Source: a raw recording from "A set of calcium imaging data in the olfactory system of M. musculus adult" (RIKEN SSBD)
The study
The authors use in vivo two-photon GCaMP imaging in adult mice to record sensory neurons in the nose, their axon terminals in olfactory bulb glomeruli, and mitral/tufted cells, comparing activity during nasal airflow and during odors.

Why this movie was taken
It is one of a series of repeated trials at several airflow rates (50, 100, 200 and 300 appear, probably mL/min). This is rate 200, field anterior2, trial 3, showing olfactory sensory neuron axon terminals in glomeruli; the GCaMP variant is not recorded. Both panels show the same 509 x 509 µm field. Left: fluorescence in gray. Right: dF/F against the mean of 0-9 s (black no change, red to yellow to white increase, blue to cyan decrease). There are 104 frames, 0.429 s apart, from 0.0 to 44.2 s, with a 3-frame running mean. Stimulus times are not recorded; airflow onset at about 13 s is inferred from sampled trials of the series, and the end is unknown. Motion and bleaching are uncorrected. The scan is too slow to resolve sniffs, and fast flicker or banding may be aliasing. The recording was not chosen for its content and may be uneventful.

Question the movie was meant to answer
Does calcium in sensory axon terminals change with nasal airflow, and if so when and where in the field?

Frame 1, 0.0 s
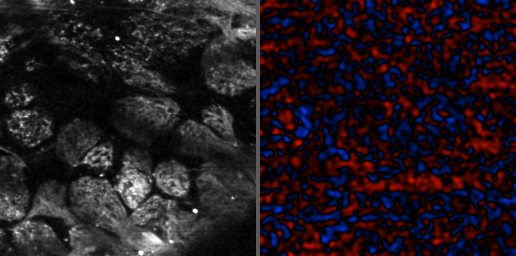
Sensory axons from the nose end here in the glomeruli of the olfactory bulb, the rounded, mesh-like balls of GCaMP-filled terminals, mostly about 60-130 µm across. The dark gaps between them probably hold unlabelled periglomerular cells and vessels, and the streaky fibres entering and skirting the balls are probably axon bundles of the olfactory nerve layer. From other work, each glomerulus collects axons from neurons expressing one odorant receptor, so it acts as a single channel. Spikes arriving from the nose open presynaptic calcium channels, and the calcium that enters releases glutamate onto mitral and tufted cells. Many of these neurons also respond to the mechanical force of airflow, partly through the same cAMP cascade that detects odorants. The experiment asks which channels airflow recruits, and when.

For now the terminals are at rest, within the baseline period. Resting brightness differs among glomeruli, but that mixes indicator level, axon density and focal depth with calcium, so it does not rank their activity. In dF/F, small rises and falls are scattered over glomeruli and gaps alike, and none fills a glomerular outline. The horizontal streak crosses several glomeruli and the spaces between, as slight motion or scan-line noise would, so it is not evidence of one channel firing.

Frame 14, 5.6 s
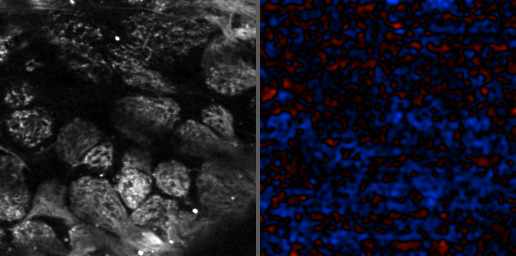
The sensory terminals remain at rest, with no glomerulus recruited during these first seconds of baseline. Small rises come and go without filling a glomerular outline, as expected if no single receptor channel is receiving a sustained volley from the nose.

Only at the end, between 4.7 and 5.6 s, does dF/F dip weakly across much of the middle and lower field. A shared pause in breathing-driven input could lower terminal calcium in many glomeruli at once, as could GABA or dopamine from periglomerular cells, which in other work suppresses presynaptic calcium entry. But either should follow glomerular borders, whereas this dip runs through glomeruli and the gaps between them, in loose horizontal bands, and takes a similar 1.5-2% from dim and bright tissue. The glomeruli keep their texture and stay in place to within about 0.1 µm, so a change in detected light is more likely than tissue movement, and bleaching alone would be more gradual.

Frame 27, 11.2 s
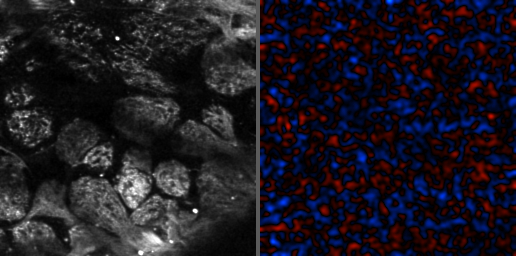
The sensory terminals stay at rest to the end of the nominal baseline and about 2 s beyond, and no glomerulus separates from its neighbours. The earlier dip lingers to 6.4 s and is mostly gone by 7.3 s. A weak, broad rise replaces it at 8.6 s and breaks up into mixed small rises and falls by 10.3-11.2 s. Because the signal recovers, bleaching cannot explain the dip.

Slow, shared changes in breathing-driven input could raise and lower terminal calcium across many channels, and frames this slow could alias sniffing into such a swing. But the rise, like the dip, runs in loose bands across glomeruli and the gaps between them while the tissue hardly moves, so a change in detected light remains likelier. Weak shared activity hidden beneath it cannot be excluded. These swings, 1-3% when averaged over a glomerulus, set a practical floor: an airflow response should exceed them, last several frames and follow glomerular borders.

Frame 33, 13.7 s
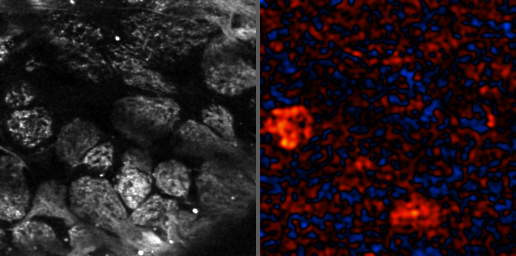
Sensory terminals in two glomeruli, about 300 µm apart, now take up calcium, the first change to clear the floor set earlier. Near the inferred airflow onset, the round, meshy glomerulus at the left edge goes from no rise at 13.3 s to about 9% at 13.7 s, matching its outline and sparing some hollows in the mesh. The smaller glomerulus just below the brightest one rises about 8%, perhaps emerging from a broad weak increase at 13.3 s. Frame averaging blurs exact onset and order.

Most neighbours stay near baseline, so tissue movement or a light change is unlikely. Probably these two receptor channels receive a synchronous volley, as airflow bends cilia or carries trace odorants to the nose; this movie cannot separate the two.

The small meshy glomerulus between them may be rising weakly. The upper-right glomerulus gained about 3% at 12.4-13.3 s and is already easing, and the thin sliver beside a right-hand glomerulus, present since about 11.6 s, hugs its edge; both precede the responses and neither is growing, so slight displacement or light change is more likely than recruitment.

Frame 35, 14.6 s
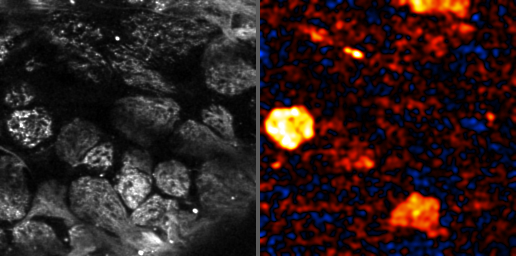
The responding sensory terminals keep accumulating calcium, and more glomeruli join them. In the left-edge glomerulus dF/F climbs at each frame, from about 9% to 40%, until nearly the whole outline, hollows included, is strongly raised, and its mesh visibly brightens. The one below the brightest glomerulus reaches about 18% and gains sharper borders. Successive spike volleys probably add calcium faster than the terminals clear it, though indicator kinetics and frame averaging also stretch the climb.

A glomerulus cut by the top edge rises at 14.2 s and strongly by 14.6 s. Its one-frame lag may be only line-by-line scanning rather than slower recruitment. Below it, a short oblique streak strengthens, with a weaker patch in line with it, probably an active axon fascicle or a few terminals.

The small meshy glomerulus climbs more slowly, from about 3% to 9%, which makes a modest response likely. Most neighbours remain near baseline, so recruitment is selective by channel. The right-hand sliver fades, unlike these growing responses.

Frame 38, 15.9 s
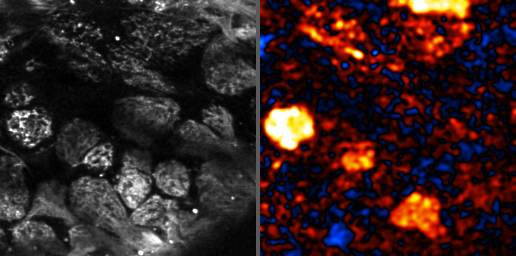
The recruited channels now diverge: some sensory terminals approach a steady calcium level while others are still filling. The left-edge glomerulus gains only a little more and the lower one barely changes, as if calcium entry and clearance are coming into balance, though indicator or display saturation could also flatten the strongest signal. The top-edge glomerulus doubles its rise. The small meshy glomerulus strengthens until it nearly fills its outline, confirming the modest response suspected earlier. Its slower rise may reflect weaker or less synchronous input from the nose. The large dim glomerulus at the right margin rises by about 4%, too little to be sure of.

Speckled rises also spread through two loose meshworks of terminals in the upper field, around the bright streak and below the top-edge glomerulus. The streak is thus probably part of a sparsely filled, responding glomerulus.

Two structures lose signal instead. Terminals cut by the upper left edge, above the strong left-edge glomerulus, fall from 14.6 s to about 6% below baseline, and a compact decrease emerges at 15.4 s over a small glomerulus near the bottom edge, also reaching about 6%. Presynaptic inhibition or reduced sensory input could lower calcium there. The bottom-edge glomerulus has hardly moved sideways, so displacement is a weak explanation for its loss, but two averaged frames are too few to settle it.

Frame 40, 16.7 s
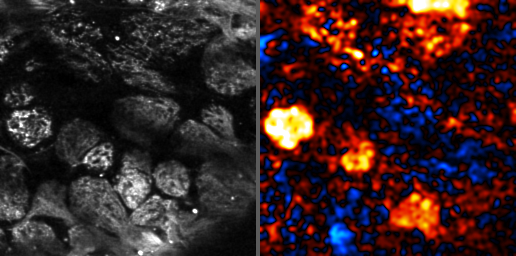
The recruited sensory terminals now hold their calcium high, so input from the nose is probably continuing rather than ending as one brief volley. The left-edge and top-edge glomeruli stay strongly raised. The small meshy one climbs further, from about 19% to 24%, while the one below the brightest glomerulus becomes slightly patchier and no stronger. The two upper meshworks keep their speckled rises, as expected if active terminals are sparse there.

Signal meanwhile keeps falling in the small glomerulus near the bottom edge, to about 11% below baseline, and in the terminals at the upper left edge, to about 8%. The decreases have now lasted over a second and are unlikely to be noise. Olfactory sensory neurons fire without odor and keep glomeruli tonically active in awake mice (PMC13116878), so there is calcium to lose: periglomerular GABA or dopamine could be suppressing its entry, or these two receptor channels may be receiving less from the nose. Sideways movement of the bottom-edge glomerulus, a few tenths of a micron, is far too small to dim all of it this much. Much weaker decreases, about 1%, reach the large glomerulus above it and cross the large central glomerulus, its right-hand neighbours and the gaps between. That broad part ignores glomerular borders, so slight tissue movement may contribute and widespread inhibition is not established.

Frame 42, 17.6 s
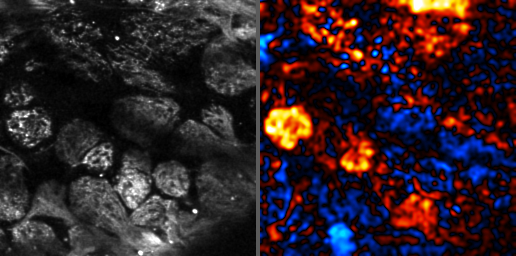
Most recruited sensory terminals lose calcium together while staying well above rest, so clearance now outpaces entry. The left-edge glomerulus fades by about a third from 16.7 s and hollows reappear within its mesh. The one below the brightest glomerulus and the small meshy one weaken in similar proportion, the upper meshworks lose about a quarter, and the top-edge one falls least and remains strong. A drop shared by this many channels probably starts upstream, with weaker airflow, a change in sniffing or receptor-neuron adaptation, though shared presynaptic inhibition is possible; with stimulus timing unknown, it is not evidence that airflow has stopped.

Signal falls further in the small bottom-edge glomerulus, to about 15% below baseline across its whole outline, and in the upper-left terminals, to about 12%. The weaker decrease in the large central glomerulus also fills more of its textured part, but it averages only about 2% and its pattern is largely what a displacement of under a micron would produce. Decreases among the right-hand neighbours still cross gaps, so tissue displacement remains the better explanation there.

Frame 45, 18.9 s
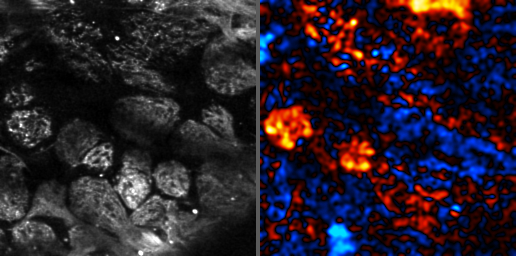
The recruited channels now lose calcium at different rates, so input from the nose is probably waning or adapting channel by channel rather than stopping everywhere. Calcium in the lower responder falls fastest, and by 18.9 s the glomerulus has broken into weak patches averaging about 4%, a quarter of its peak. The left-edge glomerulus halves again, from about 29% to 15%, but stays clearly raised. The small meshy one changes little, and the top-edge one, down by about a quarter since 17.6 s, remains the strongest. The sparse meshwork beneath the top-edge glomerulus fades more than its counterpart farther left. Receptor-neuron adaptation or presynaptic inhibition could differ among channels; a common weakening of airflow would also silence the least-driven terminals first.

The small bottom-edge glomerulus and the upper-left terminals hold their decreases, keeping local suppression or lost input likely. Elsewhere, faint decreases spread into the upper-right glomerulus. In the central glomerulus and its right-hand neighbours, thin rises line the upper margins above the decreases, a pairing that favours tissue displacement over local suppression.

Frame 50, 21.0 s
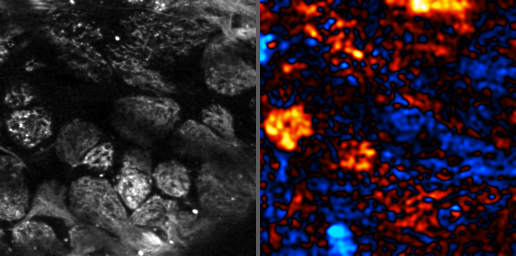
The most strongly recruited sensory terminals settle at a lower but sustained calcium level, so input from the nose is probably still arriving, partly adapted. The left-edge glomerulus stops declining at about 15% at 18.9-19.3 s, then climbs back to about 20% by 20.6 s and holds; a renewed, stronger volley or aliased sniffing could both do this. The top-edge glomerulus holds near 30%. Simple washout after airflow ended should have kept both falling. The small meshy glomerulus becomes patchier, and the one below the brightest stays near 5%, so weaker channels show no comparable recovery.

The small bottom-edge glomerulus keeps its decrease, about 16-18% over its whole outline and deepest toward the top, and the upper-left terminals stay about 15% down. Lasting suppression or lost tonic input is the better explanation: the bottom-edge glomerulus has shifted sideways by only about 0.3 µm, and its decrease lacks the paired rise that displacement leaves. Among the right-hand neighbours, decreases strengthen toward 19.7 s and then ease, still paired with thin rises along upper margins, while the upper-right glomerulus remains weakly lowered. This supports tissue shift over widespread inhibition.

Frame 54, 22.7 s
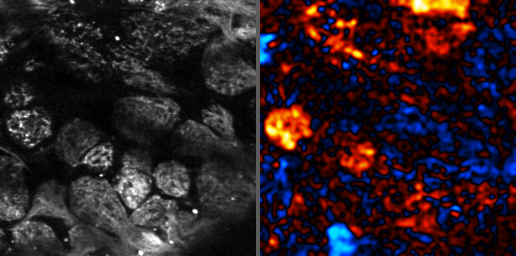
The sensory terminals keep receiving input in the strongest channels, and weaker channels begin to recover calcium. The left-edge and top-edge glomeruli hold their rises almost unchanged, while the small meshy one stays modestly raised. Nine seconds after the first responses, this plateau makes lingering indicator decay an unlikely explanation and supports continuing, partly adapted drive.

Beneath the top-edge glomerulus, the sparse meshwork that faded by 18.9 s gathers its scattered rises into a more continuous patch, gradually from 21.9 to 22.7 s. The meshwork farther left, around the streak, strengthens by a similar small amount, so the recovery is shared by at least two channels. Their axons may be firing more together, or presynaptic inhibition may be easing; aliased sniffing could also contribute.

Meanwhile, decreases over the upper-right and central glomeruli weaken together with the thin rise along the central one's upper margin, as expected if displaced tissue is settling back. That settling could exaggerate the meshworks' recovery. The small bottom-edge glomerulus and the upper-left terminals do not recover; the bottom-edge decrease becomes more even, keeping local suppression or lost input likely.

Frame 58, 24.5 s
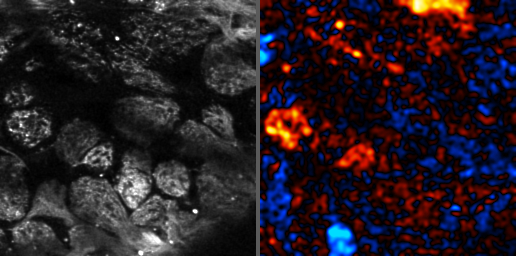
Several recruited sensory terminals lose calcium again after a brief shared rebound, so the drive behind the plateau is probably easing across channels. The small meshy glomerulus, the top-edge one and both upper meshworks hold or gain a little to about 23.2-23.6 s, and the left-edge glomerulus holds with them. By 24.5 s the left-edge glomerulus has dropped by about a third from 23.2 s and hollows open in its mesh, the small meshy one has lost a similar share, and the two meshworks have broken into faint patches and spots. The top-edge glomerulus slips only slightly and stays strong. Falls beginning together at about 24 s are what waning or ending airflow would produce; adaptation, presynaptic inhibition or a slow, aliased swing in sniffing remain possible while the top-edge channel holds.

A weak rise spanning the lower responder and its surroundings also fades. A bright spot nearby keeps a decrease paired with a rise on its opposite side, showing that slight displacement persists. Displacement may also contribute to the decrease spreading in the large glomerulus below the left-edge one. The small bottom-edge glomerulus and the upper-left terminals remain lowered.

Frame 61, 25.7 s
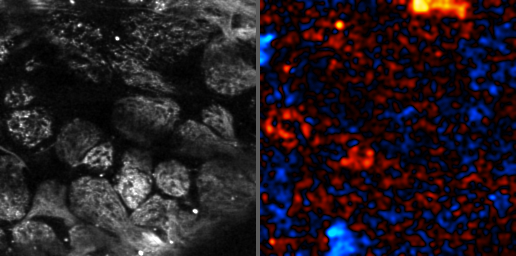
The sensory terminals are now losing calcium in most of the recruited channels together, so clearance outpaces entry and input from the nose is probably failing broadly. The left-edge glomerulus falls at every frame from 24.5 to 25.7 s, from about 13% to 5%, until only weak strands of its mesh stay raised. The small meshy one also weakens and turns patchy, while the oblique streak in the upper meshwork fades into its surroundings.

This shared, continuing fall makes the end or sharp weakening of airflow at about 24 s the likeliest cause. The left-edge glomerulus also collapses between about 22 and 25 s in repeat trials at this and a higher rate, which points to a timed stimulus more than to chance sniffing. The top-edge glomerulus has begun to fall too, more slowly, perhaps because its larger calcium load takes longer to clear or some input remains.

The small bottom-edge glomerulus begins moving back toward baseline at the same moment, its decrease easing from about 16% to 13%, with a smaller recovery in the upper-left terminals. Suppression that depends on airflow would lift this way. The large glomerulus below the left-edge one keeps a decrease beside a thin rise along its margin, more like tissue settling.

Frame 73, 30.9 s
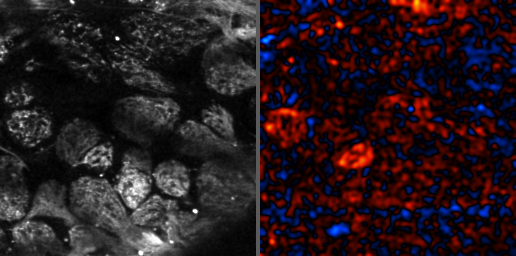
The strongest channel is now clearing its calcium while weaker ones keep a residue. The top-edge glomerulus, already falling at 25.7 s, drops to about 10% by 28.3 s and then holds near 9%, a broken, modest rise, to 30.9 s. A fall spread over about four seconds in all probably reflects tapering input or slow clearance of a large calcium load, more than indicator decay alone.

The left-edge glomerulus has finished its fast fall and stays near 5%, with only slight changes. The small meshy one stays modestly raised, dips at 30.0 s and fills its outline at 30.9 s. Simple washout after airflow ended accounts for the falls but not for these residues. Ordinary breathing or weak remaining airflow could sustain them. A faint broad rise, including the central glomerulus, accompanies that last increase, so a shared change in signal may inflate it.

The small bottom-edge glomerulus recovers steadily, from about 13% to 2% below baseline, until only a small lowered patch remains, and the upper-left terminals recover more than half of their loss. Their return as the airflow responses decay fits suppression, or loss of tonic input, that depends on airflow and then lifts.

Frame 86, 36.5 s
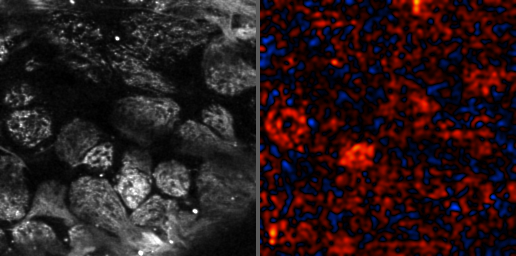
The airflow-evoked response is largely over, but sensory terminals in two channels keep calcium modestly above baseline. The top-edge glomerulus finishes draining: its rise breaks up by 32.6 s, and only a narrow strip remains from 34.8 s. The left-edge glomerulus instead stays raised by about 5%, increasingly as a ring around a quiet core. The small meshy one weakens at 32.6 s, refills by 33.5 s and holds. That dip came as signal fell across much of the field, so a light change or aliased breathing may explain it. Tonic, breathing-driven input could sustain both channels. A displacement of a few tenths of a micron, suggested by the fixed decrease on the left-edge glomerulus's inner side, could shape the ring but would hardly raise the glomerulus's average.

The small bottom-edge glomerulus loses its decrease by about 33 s and ends near 5% above baseline, slightly beyond the broad rise around it, so suppression may have lifted with a small rebound. The upper-left terminals return nearly to baseline by 36.5 s. Both recoveries outlast most responses, as slow release would. From 34.8 s a faint rise spreads across glomeruli and gaps, reaching the upper-right glomerulus by 36.5 s; ignoring borders, it is probably not new recruitment.

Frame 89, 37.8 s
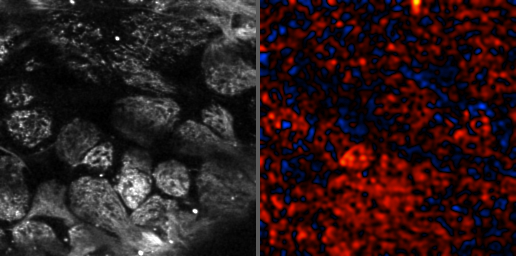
Sensory terminals in the small meshy glomerulus keep their calcium modestly raised, while the left-edge glomerulus loses part of its residual signal. The small one stays filled through 36.9 s, then weakens slightly, mainly on its right side. The left-edge ring breaks into patches by 37.3-37.8 s, as if weak breathing-driven input is fading there, although slight displacement also shapes its pattern.

A broad rise builds from 36.9 s and strengthens by 37.3-37.8 s across the large lower glomerulus, the brightest one beside it, its right-hand neighbour and the gaps between, reaching only about 4-6%. Shared, aliased breathing input could load many terminals at once. But a rise that crosses borders, scales with resting brightness and is not matched by measurable sideways movement better fits a change in detected light or focus. The upper-right glomerulus keeps a faint rise of about 3%, too weak and diffuse to count as recruitment yet. No channel shows a fresh, outlined response.

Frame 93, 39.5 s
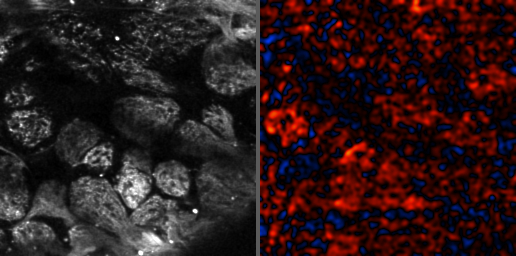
Sensory terminals in the left-edge glomerulus regain calcium, so the fading I described at 37.8 s was temporary. The rise strengthens by 38.6 s and holds to 39.5 s, following the meshwork and sparing hollows while the broad signal lower in the field weakens. Renewed or more synchronous breathing-driven input probably loads this sensitive channel again, though the rise is far below its airflow peak and a small displacement could still shape it.

The small meshy glomerulus does not share the gain: its signal contracts from a filled outline at 38.2 s to a crescent along its upper-left rim. Uneven firing among its axons is possible, but a one-sided crescent better fits tissue shift.

The broad rise breaks into horizontal bands with decreases beneath them, and signal also drops in a terminal-poor gap below the left-edge glomerulus, favouring movement or light change there. A patchy rise returns within the upper-right glomerulus from 38.6 s, too weak to count as recruitment. The top-edge remnant dwindles further.

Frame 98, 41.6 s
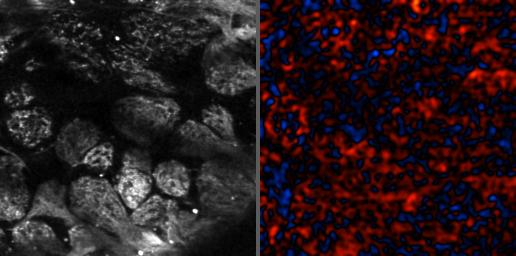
Sensory terminals in the two residual channels lose most of their remaining calcium signal almost together, so the input behind the late rebound is probably waning. The left-edge glomerulus holds its rise until about 40.3 s, thins to a ring by 40.8 s, then breaks into rim fragments around a core slightly below baseline. The small meshy one first refills beyond its crescent by 40.3 s, then fades to a short streak by 41.6 s. That brief refilling makes a fixed tissue shift a less complete explanation for the crescent than I suggested at 39.5 s.

A shared drop in breathing-driven input, possibly aliased, could lower both channels. But the broad rise across glomeruli and gaps fades too, and a decrease develops along the inner margin of the large glomerulus below the left-edge one, so displacement or a light change probably contributes. The upper-right glomerulus behaves differently: it keeps a rise of about 4%, stronger toward the upper margin of its textured part, while most of the field fades. Sideways movement explains little of that pattern, so weak late input there is possible but unproven.

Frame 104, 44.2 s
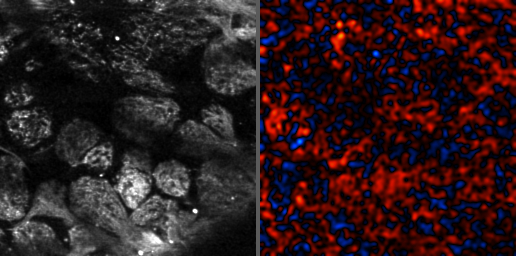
Sensory terminals in the left-edge glomerulus refill once more, so the waning I described at 41.6 s was only a dip. The signal climbs from rim fragments to a patchy rise by 42.9 s and largely holds to the end. Breathing-driven input, possibly aliased, probably modulates this channel, but a decrease deepening along its lower margin suggests displacement contributes. The small meshy glomerulus is near the field-wide level and shows a crescent again, now with a decrease inside it, reviving tissue shift there.

The upper-right glomerulus fills much of its textured part at 42.5-42.9 s, reaching about 6%, then eases. It has risen slowly since about 35 s, and in a repeat at the lowest airflow rate the same glomerulus lights up strongly, within its outline, well after the airflow responses, so weak late input is plausible here. A few terminals or a fascicle in the left upper meshwork rise from 43.8 s, too late to follow. A diffuse rise over the brightest glomerulus also crosses borders.

Overall, terminal calcium rose in a few channels near the inferred airflow onset and mostly decayed after about 24 s, while two others lost signal over the same period; causes of the late swings remain unresolved.

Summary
Olfactory sensory axons end in glomeruli, where arriving spikes open presynaptic calcium channels and trigger glutamate release. Other work shows that each glomerulus collects axons from neurons expressing one receptor, so it acts as one channel.

Until about 13 s, no channel separated from the weak, border-crossing fluctuations. At 13.7 s calcium rose in the left-edge glomerulus and the one below the brightest glomerulus. The top-edge glomerulus followed at 14.2-14.6 s, while the small meshy one climbed to a peak at 16.7 s as speckled rises spread through two sparse upper meshworks. Most other glomeruli stayed near baseline, but terminals at the upper left edge lost signal from 14.6 s and a small bottom-edge glomerulus from 15.4 s.

Most responders fell together around 17-18 s. The lower one dropped to about a quarter of its peak by 18.9 s; the left-edge and top-edge glomeruli held a lower plateau to about 24 s, probably sustained by partly adapted drive. The left-edge one then fell within about 1.5 s, while the top-edge one drained mainly between 24.5 and 28.3 s, as the two lowered structures began to recover. Weak left-edge and small-meshy signals fluctuated late, with breathing-driven input, light changes and slight displacement all possible.

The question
Yes, in a few channels. Terminal calcium rose selectively from about 13.7 s in four compact glomeruli (left edge, top edge, small meshy, below the brightest) and, more sparsely, in two upper meshworks. Frames at 13.7-16.7 s show this best: the compact rises match glomerular outlines, exceed baseline swings and last many frames. Two other places, the small bottom-edge glomerulus and the upper-left terminals, decreased instead, best seen at 18.9-22.7 s. The 36.5 s frame shows that most responses had decayed.

The same glomeruli rise at 13.7-14.6 s, with the small meshy one clear by 16.3 s, in three repeats at this rate, and also in one trial each at the lowest and highest rates. At rate 300 the responses were larger and included more glomeruli. That recurrence makes airflow the likely cause. Without recorded stimulus times these trials still cannot separate force from trace odorants, and the end near 24 s is inferred from the shared fall. Late swings answer nothing clearly.

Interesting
1. The small bottom-edge glomerulus lost about 17% of its signal across its whole outline, from 15.4 to about 33 s, and terminals at the upper left edge lost about 15%. Both decreases recur in all five other trials examined, at three airflow rates, and sideways movement is too small to explain them. Periglomerular inhibition, or airflow lowering the tonic firing of these receptor channels, are the main candidates. Confidence that signal falls with airflow is fairly high, but low for the mechanism; an airflow-locked focus change is not fully excluded. Repeats with a calcium-insensitive marker, then GABA-B and D2 receptor blockade, would test this.

2. Responding channels kept different time courses: within 5 s of onset the lower one fell to about a quarter of its peak, the left-edge one to about a third, and the top-edge one kept nearly two thirds. The difference is clear here; its cause, whether adaptation, presynaptic inhibition, input strength or indicator saturation, is unknown. In the rate-300 trial the lower responder held its calcium throughout, so stronger drive may sustain it. Repeats across airflow rates, with faster imaging and simultaneous respiration recording, could separate these.

3. The upper-right glomerulus, silent during airflow, crept up to about 6% late in the recording, little above the field-wide drift. In one trial at rate 50 it rose by about 30% within its outline from about 28 s, so this channel can switch on after airflow. Whether the weak rise here is the same event, perhaps a stray odor or delayed input, is uncertain. Longer recordings in filtered air with the airflow trace would test it.

